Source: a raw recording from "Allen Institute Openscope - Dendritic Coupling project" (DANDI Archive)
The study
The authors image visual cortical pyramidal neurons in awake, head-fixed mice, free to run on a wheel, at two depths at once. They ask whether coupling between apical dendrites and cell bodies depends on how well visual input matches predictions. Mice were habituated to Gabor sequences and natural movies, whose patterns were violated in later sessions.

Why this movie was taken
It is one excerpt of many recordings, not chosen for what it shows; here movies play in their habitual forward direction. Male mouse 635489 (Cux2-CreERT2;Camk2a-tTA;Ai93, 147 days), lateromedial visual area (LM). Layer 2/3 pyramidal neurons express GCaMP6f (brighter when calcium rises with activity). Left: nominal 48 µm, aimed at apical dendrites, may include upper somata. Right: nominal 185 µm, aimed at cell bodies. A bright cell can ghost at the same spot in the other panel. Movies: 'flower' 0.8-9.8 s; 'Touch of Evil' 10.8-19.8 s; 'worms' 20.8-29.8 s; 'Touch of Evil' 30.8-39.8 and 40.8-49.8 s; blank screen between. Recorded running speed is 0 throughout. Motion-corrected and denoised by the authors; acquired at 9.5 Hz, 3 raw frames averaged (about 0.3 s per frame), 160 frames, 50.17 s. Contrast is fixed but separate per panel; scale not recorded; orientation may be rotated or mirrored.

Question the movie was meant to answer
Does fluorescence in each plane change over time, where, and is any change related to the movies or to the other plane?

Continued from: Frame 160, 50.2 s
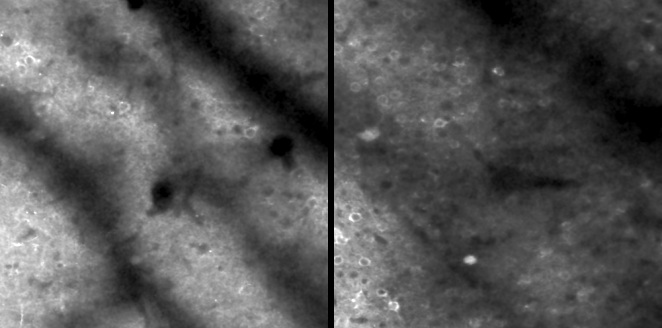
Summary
Layer 2/3 pyramidal cells receive local and feedforward drive near the soma, and much of their feedback on apical tufts. Spikes and dendritic depolarization admit calcium, which GCaMP6f reports. In this still mouse, two kinds of activity were superimposed: sparse bursts in single cells and processes, and small rises and falls of the neuropil shared by both depths.

The diffuse signal rose by up to about 4% late in 'flower' (7.6-9.5 s), in brief surges at 23.3 and 37.9 s, and for several seconds in the third 'Touch of Evil' (about 42-46 s). It fell about 4% below normal at 24-25.6 s. Many cells or processes fired within these rises, including a shallow branching arbor at 9.2 s and a deep cell at 23.3 s. Other bursts stood apart: an upper soma at 30.0 s and again at 35.7-36.6 s, and deep cells at 31.6 and 39.1 s. Most cleared within about a second, probably through calcium extrusion and buffering.

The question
Partly. Fluorescence clearly changes at both depths, in single somata, thin processes and puncta, and as a diffuse signal across both fields. The diffuse signals of the planes move together almost perfectly (correlation 0.98, no lag). Stable bright structures gain much less contrast than the neuropil, so stronger illumination is an unlikely cause; shared activity is the likelier one, though slight focus changes are not excluded. In awake visual cortex, neuropil fluctuations are known to be coherent over at least 200 µm (PMC5519560).

A relation to the movies is not shown. Onsets and offsets had no consistent effect, the diffuse signals of the three 'Touch of Evil' showings did not match, and cells did not recur at the same movie moments more often than chance. The 37.9 and 48.0 s episodes involved different cells.

Soma-tuft coupling is not shown either. Shallow signals exactly over bright deep cells are probably ghosts. A shallow process near an active deep soma at 48.0 s is too displaced to be a ghost, but stayed dark when that soma fired at 36.0 s.

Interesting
First, the whole field rises and falls together at both depths, with a surge at 23.3 s followed by a lull of over two seconds. This may be a shift in brain state or common long-range input. Abnormal synchronous events occur in some mice of this genotype (1 of 7 in PMC5604087), but these changes are small and irregular, so I would not infer them. I am confident of the shared change, less of its cause. Pupil video, field potentials and a calcium-insensitive marker would help.

Second, two persistently bright deep cells have prolonged transients: one was fading from the start, the other jumped near 1 s, at 6.9 s and at 44.5 s, with slow decays. They may have altered calcium handling or unusually sustained firing. Their spikes and nuclear filling should be checked.

Third, shallow processes light up without a visible parent soma (9.2, 21.5, 37.9 s), and the 9.2 s site was active again at 28.1 s. They could be local dendritic events, backpropagating spikes or axonal boutons. Sparse labelling and tracing each process to its soma could separate these.

